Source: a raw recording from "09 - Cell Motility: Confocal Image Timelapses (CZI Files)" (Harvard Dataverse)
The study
Live cells with a constitutive red fluorescent reporter were imaged hourly in hydrogels (3D culture inferred). Species, cell type and gel composition are not stated. Conditions are Control, Stiff and CondMed, inferred to mean untreated, gel stiffening and conditioned medium; each has three gels with three fields per gel, filmed in four sessions.

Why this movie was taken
It is one routine recording in a collection made to track cell motility, not chosen for any event. Left panel (grey): red reporter, maximum projection of 27 confocal planes (nominal step 5.67 µm). Right panel: the same signal in red over brightfield (grey, middle plane only), used by the authors to track gel drift. Both show one 639 µm field, 10x/0.30, 1.07 µm per pixel. Ten frames, 1 h apart, span 9 h; what hour 0 marks is unknown. Fluorescence is lightly smoothed, gamma 0.65, with the brightest parts saturated. Drift in xy and focus is uncorrected: motion shared by the whole field is gel or stage drift, and cells may brighten or fade by changing depth. Brightfield also shows objects outside the imaged depth, so lack of red does not mean lack of reporter. Large round outlines are unidentified.

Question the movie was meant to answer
Do cells in the control hydrogel move or change shape over these hours, beyond any shared drift?

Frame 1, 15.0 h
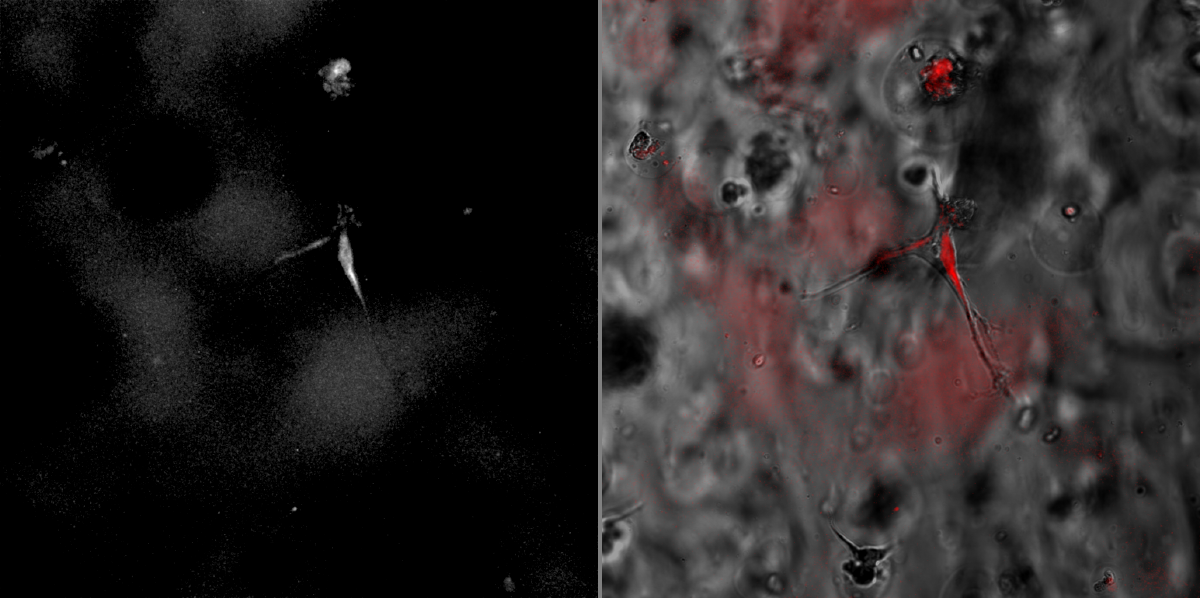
Single cells embedded in a hydrogel must grip the network around them to spread or move. In other 3D gels, mesenchymal-type cells push out actin- and microtubule-supported protrusions, adhere through integrins, pull with actomyosin and often open a path with matrix proteases; whether this gel permits all of that is not stated. The constitutive reporter fills the cell rather than marking any pathway, so it shows where the cell's volume lies. Hourly frames in this untreated control will test whether cells extend, retract or translocate relative to their neighbours, beyond shared gel drift.

At 15 h one branched structure, perhaps a single cell or two in contact, is already strongly polarised. Its reporter-filled, spindle-shaped body tapers away from a branch point, and a second labelled arm leaves at a wide angle. Brightfield follows both arms much farther, each roughly 150 µm or more from the branch point, so their thin ends probably hold too little reporter to detect. A thin sheet with a curved free edge bridges the angle between the arms and encloses a small slit beside the spindle; the long arm beyond it runs as two parallel strands with a short side spike. Such reach suggests adhesive, penetrable matrix. The granular cluster at the branch point could be debris, a dying neighbour or part of this cell. A lumpy, partly labelled body about 50 µm across, a rounded cell or a small cluster, lies nearby inside a large round outline, unspread and perhaps confined or unhealthy. The diffuse haze is probably out-of-focus fluorescence. One frame cannot show movement.

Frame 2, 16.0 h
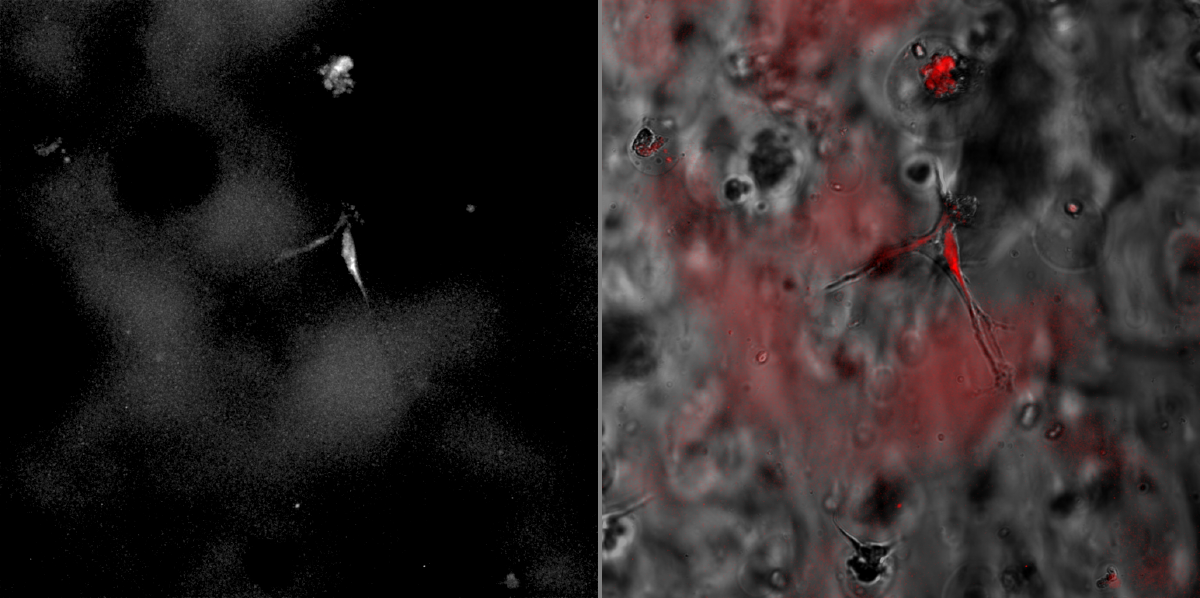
The polarised structure seems to be adjusting its reach rather than travelling. In brightfield its long side arm now ends roughly 20–25 µm nearer the branch point, well beyond the few micrometres of drift shared by its neighbours, and the remaining end looks thicker and darker. Partial retraction would fit: a tip loses adhesion and actomyosin pulls it back. The thin end could instead have tilted out of the single brightfield plane, although a small speck beside its former tip stays visible, so the plane as a whole has not shifted away. On the other long arm, the short side spike already present at 15 h stands out more clearly, through growth or better focus, while that arm's far end has barely moved.

The reporter-filled spindle stays in place beside the branch point, so its bulk has not followed either arm. Reporter now runs almost continuously from the side arm to the branch point, but a dark gap still separates it from the spindle. My reading of one branched cell is therefore unproven; two touching cells are possible. The rounded cell remains unspread.

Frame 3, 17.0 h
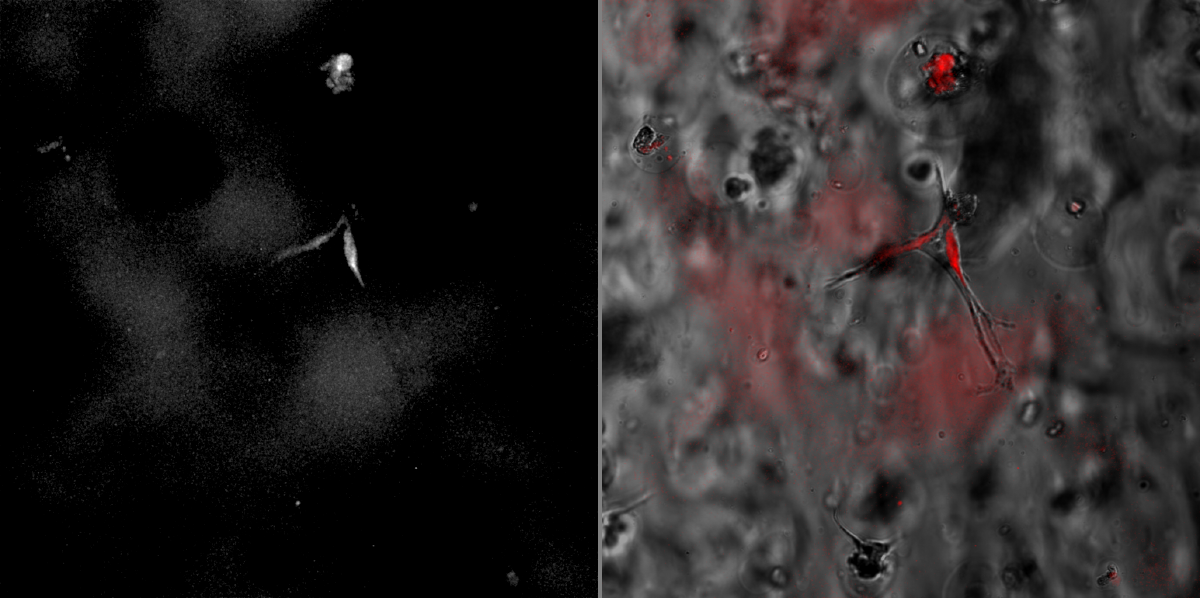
The branched structure is redistributing its labelled volume while staying anchored. The side arm now carries a thicker, more even band of reporter right up to the branch point, even though the surrounding haze has dimmed, and its signal relative to the spindle's has roughly doubled within the hour. Meanwhile the labelled tail of the spindle has shortened by roughly 10 µm. Cytoplasm may be flowing or being squeezed by actomyosin towards the side arm if the two are connected; if they are separate cells, each is reshaping on its own. A slight tilt could also change the projected lengths. The gap between arm and spindle has nearly closed, which would suit one branched cell without proving it.

In brightfield, the side arm's end has held its position, so the earlier apparent retraction has not continued. The spike on the other long arm has become a darker, blunt-tipped side branch, and the fine process that leaves that arm's far end sideways is easier to see, consistent with probing for adhesions. The brightfield arm still extends far beyond the shortened reporter tail, so this is not wholesale retraction. Neither the spindle nor the rounded cell has travelled.

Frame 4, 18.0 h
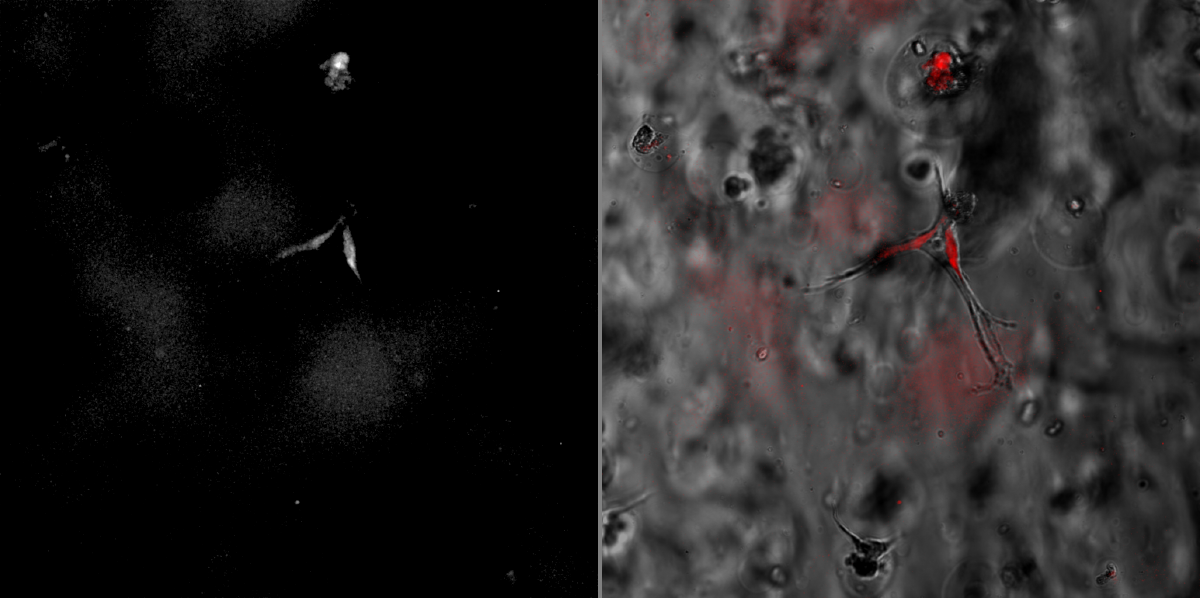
The side arm is probing forward again while the cell bodies stay put. In brightfield its far end now reaches roughly 20 µm farther as a thin, faint process, against only a few micrometres of shared drift. That recovers about the distance lost by 16 h, as if the tip had let go, paused and regrown, probably by actin-driven extension. A thin process returning to the brightfield plane could look the same.

The reporter has not followed the tip. It has instead gathered into a plumper swelling partway along the arm, while the other spindle's labelled tail draws in by a further 8 µm or so, towards the junction; dimmer signal across the field may account for part of that. With both arms now bearing a spindle-shaped body and a dark gap again visible between them, two touching cells look more plausible than they did at 17 h, when I leaned towards one. Neither possibility is settled without a nuclear or membrane marker.

Between the bodies, the slit enclosed by the thin sheet has opened into a small round outline, while the sheet's free edge still bridges the two arms. The other long arm keeps its side branch and splayed end, consistent with stable anchorage. The rounded cell remains unspread.

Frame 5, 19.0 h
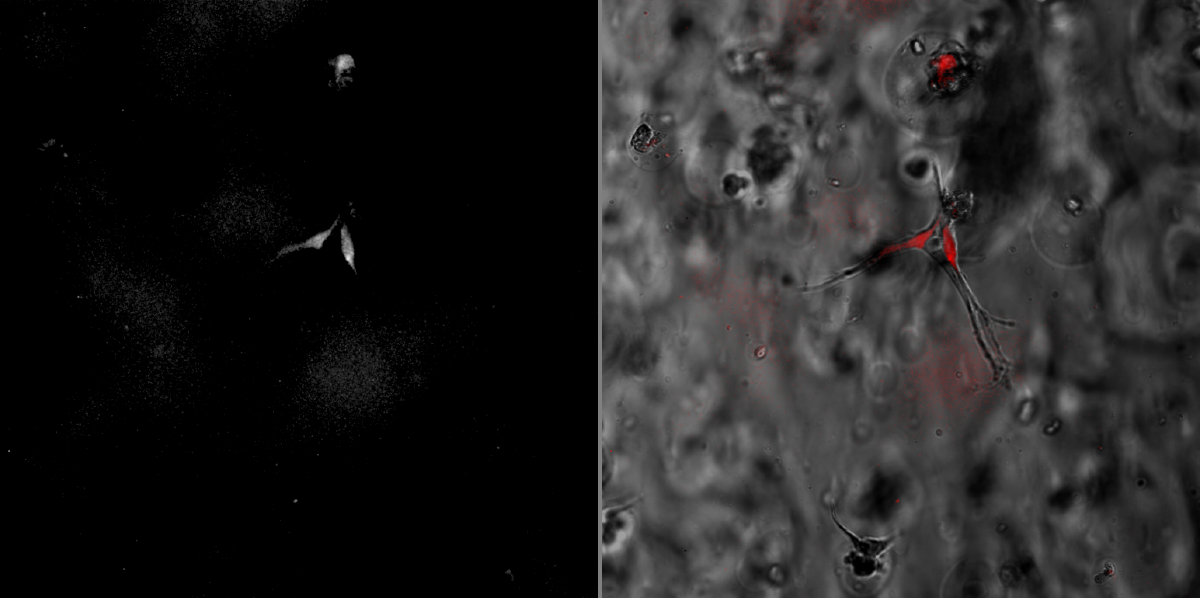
The arm that regained its reach has kept it, while the cell volume behind it has drawn in towards the branch point. In brightfield the side arm's thin end stays where it was at 18 h, consistent with new adhesions holding the tip. Its reporter-filled swelling is shorter, wider and roughly triangular, with its bulk several micrometres nearer the junction and a small corner pointing into the thin sheet that bridges the angle between the arms. This occurs even as the haze dims, so it is not a general brightening. Actomyosin could be pulling cytoplasm, perhaps with the nucleus, back towards the junction; rotation in depth could contribute.

The other spindle shortens again, its labelled tail ending roughly 5 µm nearer the junction, and it remains separated by a dark gap, so two bodies pressed close together still fit best, without proof. Its long arm and side branch hold.

The rounded cell's labelled lobes have dimmed, and in brightfield its body has shifted by about 5 µm within the stationary outline, under a smooth dome along one edge. It is probably rotating or rearranging, without spreading.

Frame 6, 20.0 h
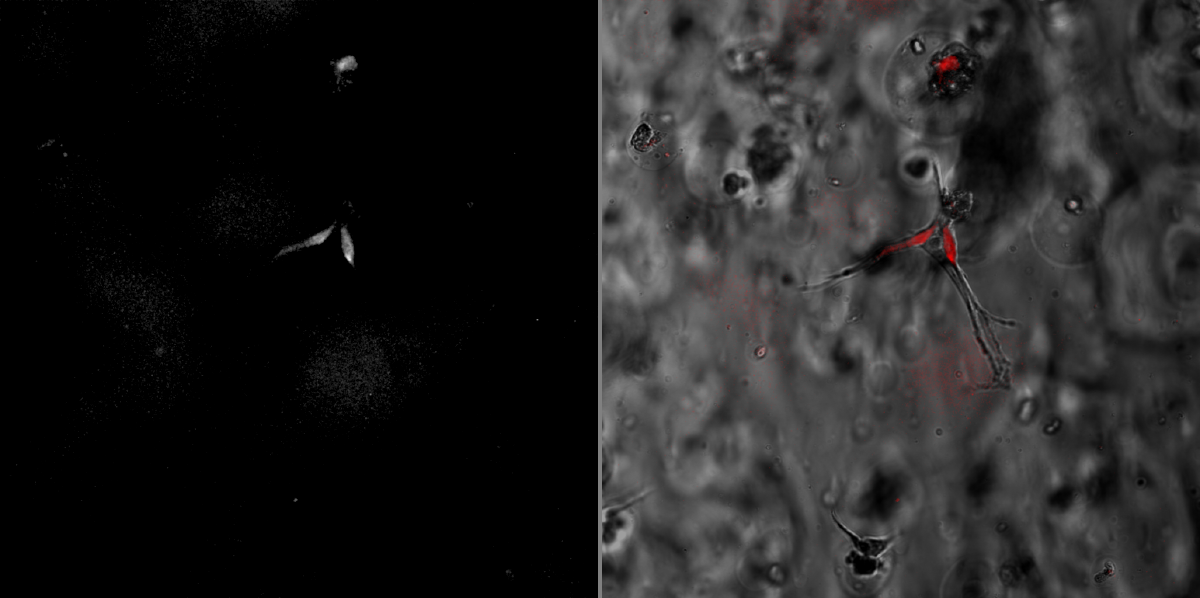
The anchored structure is reshaping its cell bodies while its main arms hold. The side arm's swelling has slimmed from a triangle into a tapered spindle, and its small corner into the angle between the arms has largely gone. The inward shift I noted at 19 h has therefore not continued, which favours a brief contraction or rotation over sustained transport of cytoplasm. The neighbouring spindle has become shorter and plumper, its labelled tail drawn in by roughly 5 µm more, probably through actomyosin tension or tilting in depth, with dimmer signal exaggerating it. The two still remain separated by a dark gap.

In brightfield, the thin sheet still bridges the two arms, but its attachment to the side arm now pinches to a sharp point. The side arm's tip and the other arm's side branch stay in place, consistent with lasting adhesions, and the long arm's far end keeps its sideways process. The rounded cell's upper labelled lobe is smaller and its lower one has nearly faded; the whole field is dimmer, so this need not mean loss of cytoplasm. It has not spread or travelled beyond its outline.

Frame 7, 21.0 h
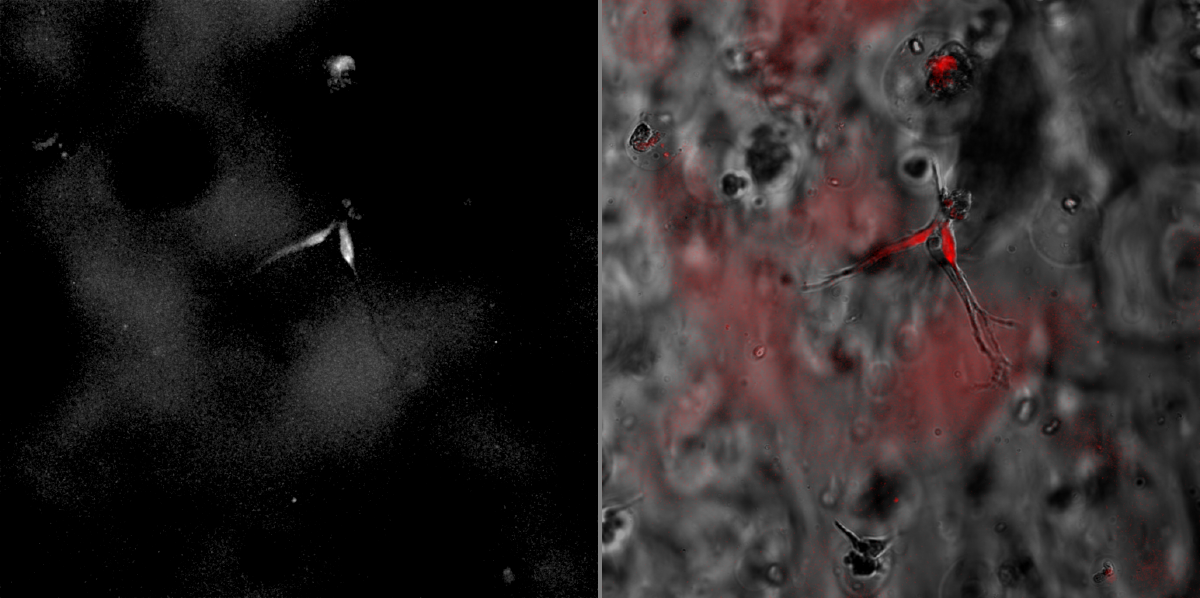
The thin sheet bridging the two arms has let go of the side arm. An hour ago its curved free edge ran from the side arm into the long arm; now the edge has pulled in and wraps closely around the small oval outline beside the spindle, leaving the side arm joined only at the junction. Loss of adhesion along a rim under tension would explain this, though neither was imaged. The released sheet is continuous with one of the long arm's two strands, which fits two touching cells but does not prove them.

The arms themselves hold: the side arm's tip and the long arm's branch stay within a few micrometres, consistent with lasting adhesion. Both reporter-filled ends appear to reach farther, but the haze, the rounded cell and the granular cluster brighten too, and fields in two other control gels brighten at this same hour, so the gain is probably optical. At a haze level like that of 17 h, the spindle's labelled tail is still roughly 10–15 µm shorter, so its earlier retraction was real.

Elsewhere, beyond the long arm's end, a compact dark cell has lost roughly 10 µm from one process and looks blunter there, perhaps partial retraction or a focus change. The rounded cell still has not spread.

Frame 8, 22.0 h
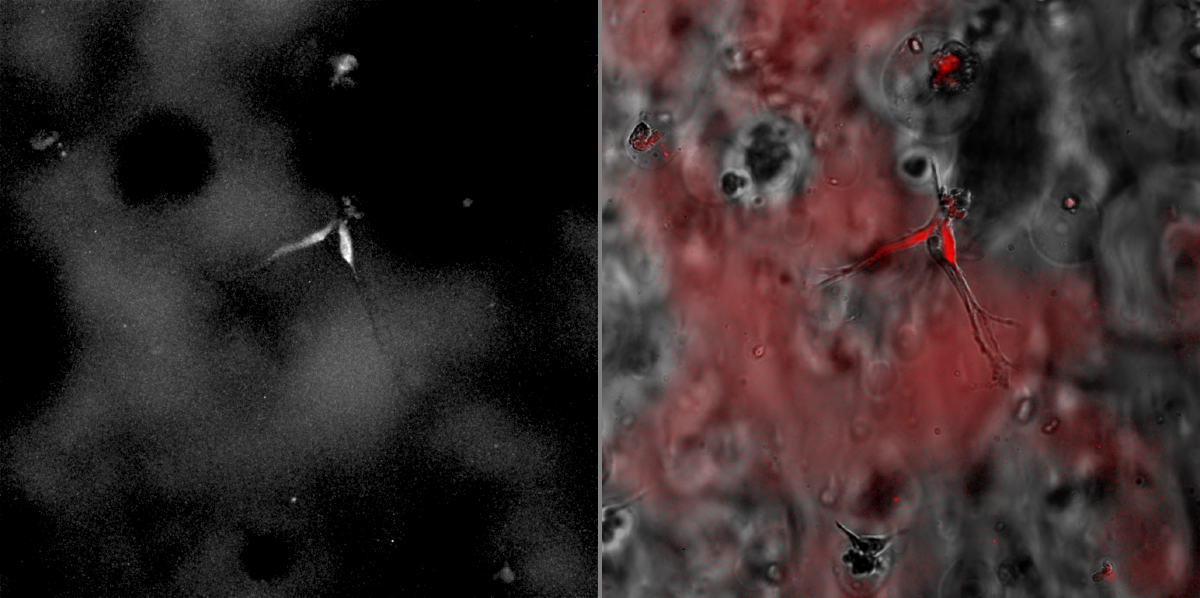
The side arm is pulling back its tip while both cell bodies hold their place. In brightfield its end lies roughly 15 µm nearer the junction, against only a few micrometres of shared drift. A small speck beside the former tip remains visible, so true retraction is likelier than a shift of the whole focal plane, though the thin end alone could have tilted away. The faint end of the reporter, which stops tens of micrometres short of that tip, is also harder to follow, but brighter haze could hide it. The tip probably lost adhesions and actomyosin drew it in. After the withdrawal by 16 h and regrowth by 18 h, the arm looks to be alternating between probing and letting go.

The other arm keeps its side branch, while the sideways process at its far end has faded. Its thin stretch appears as a dark line against the haze, so it holds little detectable reporter. Its spindle barely changes. The granular cluster at the junction has coarsened from fine grains into rounded, bubble-like units, possibly a blebbing or dying neighbour. The rounded cell's lobes rearrange without spreading.

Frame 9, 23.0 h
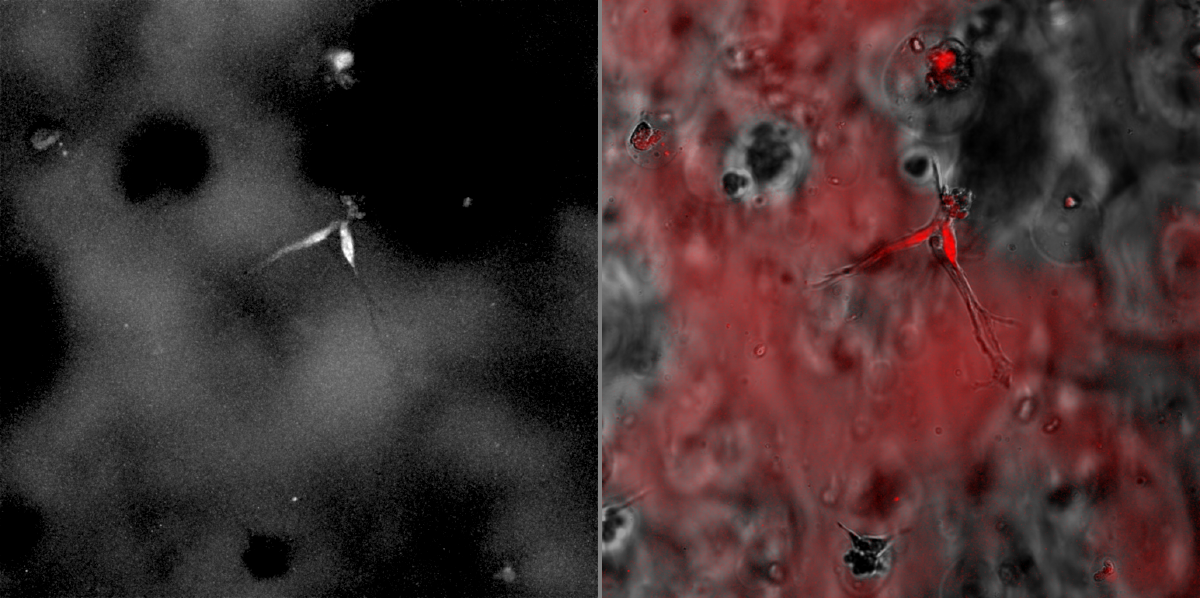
The side arm's thin end is reaching out again after last hour's withdrawal, while the cell bodies behind it stay anchored. Its end in brightfield lies roughly 10 µm farther out, recovering about half of the distance lost, against little shared drift. The reporter-filled part of the arm has not lengthened with it, so the advance belongs to a thin process carrying little cytoplasm. Renewed actin-driven extension would fit the alternation of probing and release; a small change in depth could account for part of it.

The sideways process at the other arm's far end stands out again, so its fading at 22 h was short-lived or a focus effect. The side branch holds, and the spindle has not followed either tip. The narrow gap between the two bodies remains, and the released sheet beside them has tightened by a few micrometres around the oval outline.

Near the field's edge, the compact dark cell shows a darker thin process on one side, perhaps its own probing, while its opposite process stays blunt. The rounded cell's upper lobe is brighter, with the whole field, and its labelled mass has shifted slightly, but it has neither spread nor travelled.

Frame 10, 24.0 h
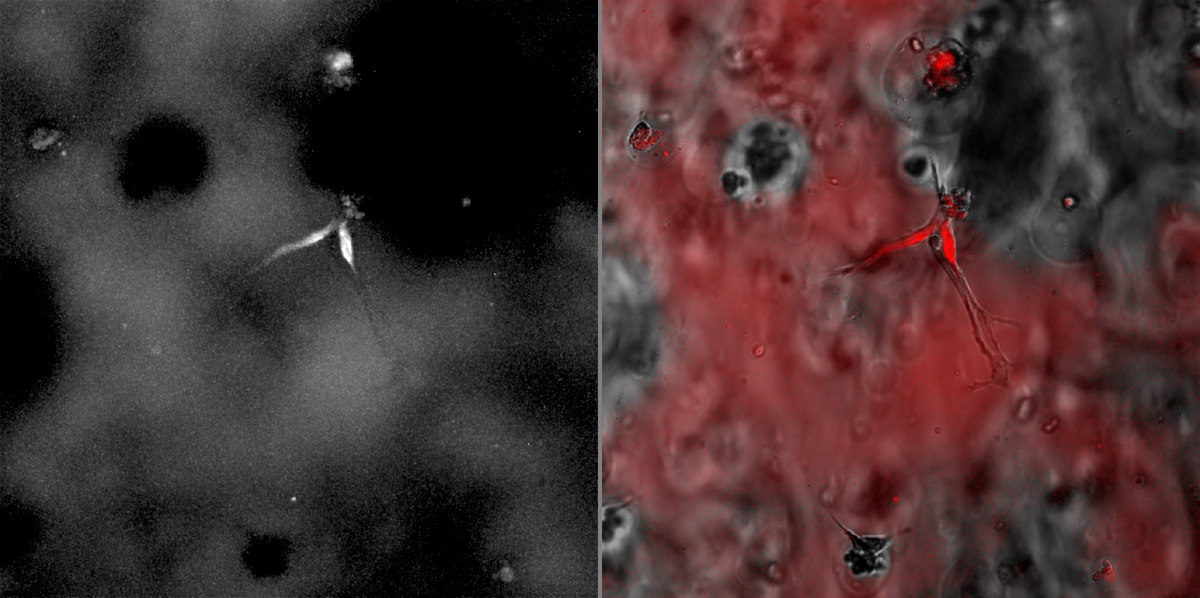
The side arm has let go again, the third withdrawal seen, while the cell bodies stay anchored. In brightfield its thin end has drawn in by roughly 25 µm and now looks darker and blunter, as it did after the 16 h withdrawal, with only a few micrometres of shared drift. The reporter-filled part has not receded, so the loss is confined to the thin, poorly labelled end, or that end left the brightfield plane. Behind it, reporter runs more evenly towards the junction, perhaps because cytoplasm has redistributed, while the neighbouring spindle hardly changes.

The long arm keeps its side branch, and its far end spreads a fine process sideways. The released sheet stays drawn tightly around the oval outline. Near the field's edge, the compact dark cell again shows the long, thin end of the process that had been blunt since 21 h, while its opposite process holds, so it is probing on one side without evident loss on the other. The rounded cell remains unspread.

Over these 9 h, the branched structure repeatedly changes shape at its tips and rearranges its bodies but shows no clear net migration; whether it is one cell or two remains unresolved.

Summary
A cell in a hydrogel can reshape only as far as its adhesions, contractility and surrounding network allow. Here one branched, spindle-bodied structure, either a single cell or two touching cells, stayed anchored at its junction for 9 h while its ends and bodies were reworked. In brightfield, the side arm's end withdrew by 16 h, regrew by 18 h, held through 21 h, withdrew at 22 h, partly regrew at 23 h and withdrew again at 24 h. Alternating actin-driven extension and adhesion loss with actomyosin pull would explain this, but neither was imaged. Other cells alternate protrusion and retraction within minutes (PMC11378911), so hourly frames may miss turns, and three withdrawals do not establish a regular cycle.

Between 15 and 20 h the spindle's labelled tail drew in steadily towards the junction, then held, while the side arm's body thickened: its signal rose from about a third of the spindle's to near parity by 19 h. A thin sheet bridging the two arms released the side arm between 20 and 21 h and gathered around a small oval beside the spindle. The other long arm kept its side branch and splayed end. The granular cluster at the junction coarsened into bubble-like units by about 22 h. The rounded cell shifted about 5 µm within its outline at 19 h without spreading. The field-wide dimming to 20 h and brightening from 21 h is probably optical: fields in two other control gels follow the same course at the same hours.

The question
Partly answered. Shape change beyond shared drift is clear in the branched structure. Its brightfield side-arm end shifts by tens of micrometres between 15, 17, 20, 22 and 24 h and finishes roughly 35–40 µm nearer the junction, while neighbours share about 10 µm of drift in total. A speck beside the original tip stays visible throughout, so the whole plane did not shift, although the thin end alone could have tilted out.

Translocation is not evident. Relative to their neighbours, the junction, the rounded cell and the compact dark cell near the field's edge finish close to where they were at 15 h. The spindle's centre of labelled volume moves roughly 10 µm towards the junction, by losing its tail rather than by travelling. Slow migration, movement in depth and movement between hourly frames cannot be excluded. One field cannot represent the control condition.

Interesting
The labelled spindle shortens inside a lasting arm. Its reporter tail reached roughly 30 µm farther at 15 h than at 21 h, when haze was similar, and stayed short to 24 h. Cytoplasm may have withdrawn, or the long arm, which runs as two strands, may belong partly to a poorly labelled partner. Confidence: moderate to high for shortening, low for cause. Test: membrane and nuclear markers with depth-resolved imaging.

A small oval outline sits between the two bodies throughout. It starts as a slit at 15 h, rounds up by 18–20 h, and is wrapped by the released sheet from 21 h. It could be a gap in the sheet, a vacuole, a nucleus or an unlabelled cell. Confidence: high for the opening and the sheet's release, low for identity. Test: nuclear and membrane dyes with high-resolution stacks.

Spread and rounded cells coexist. Local matrix, cell health or cell state could decide which cells spread. Confidence: high for the contrast, low for cause. Test: viability dye, matrix-displacement tracking, and integrin, myosin or protease inhibition where the gel chemistry makes these relevant.

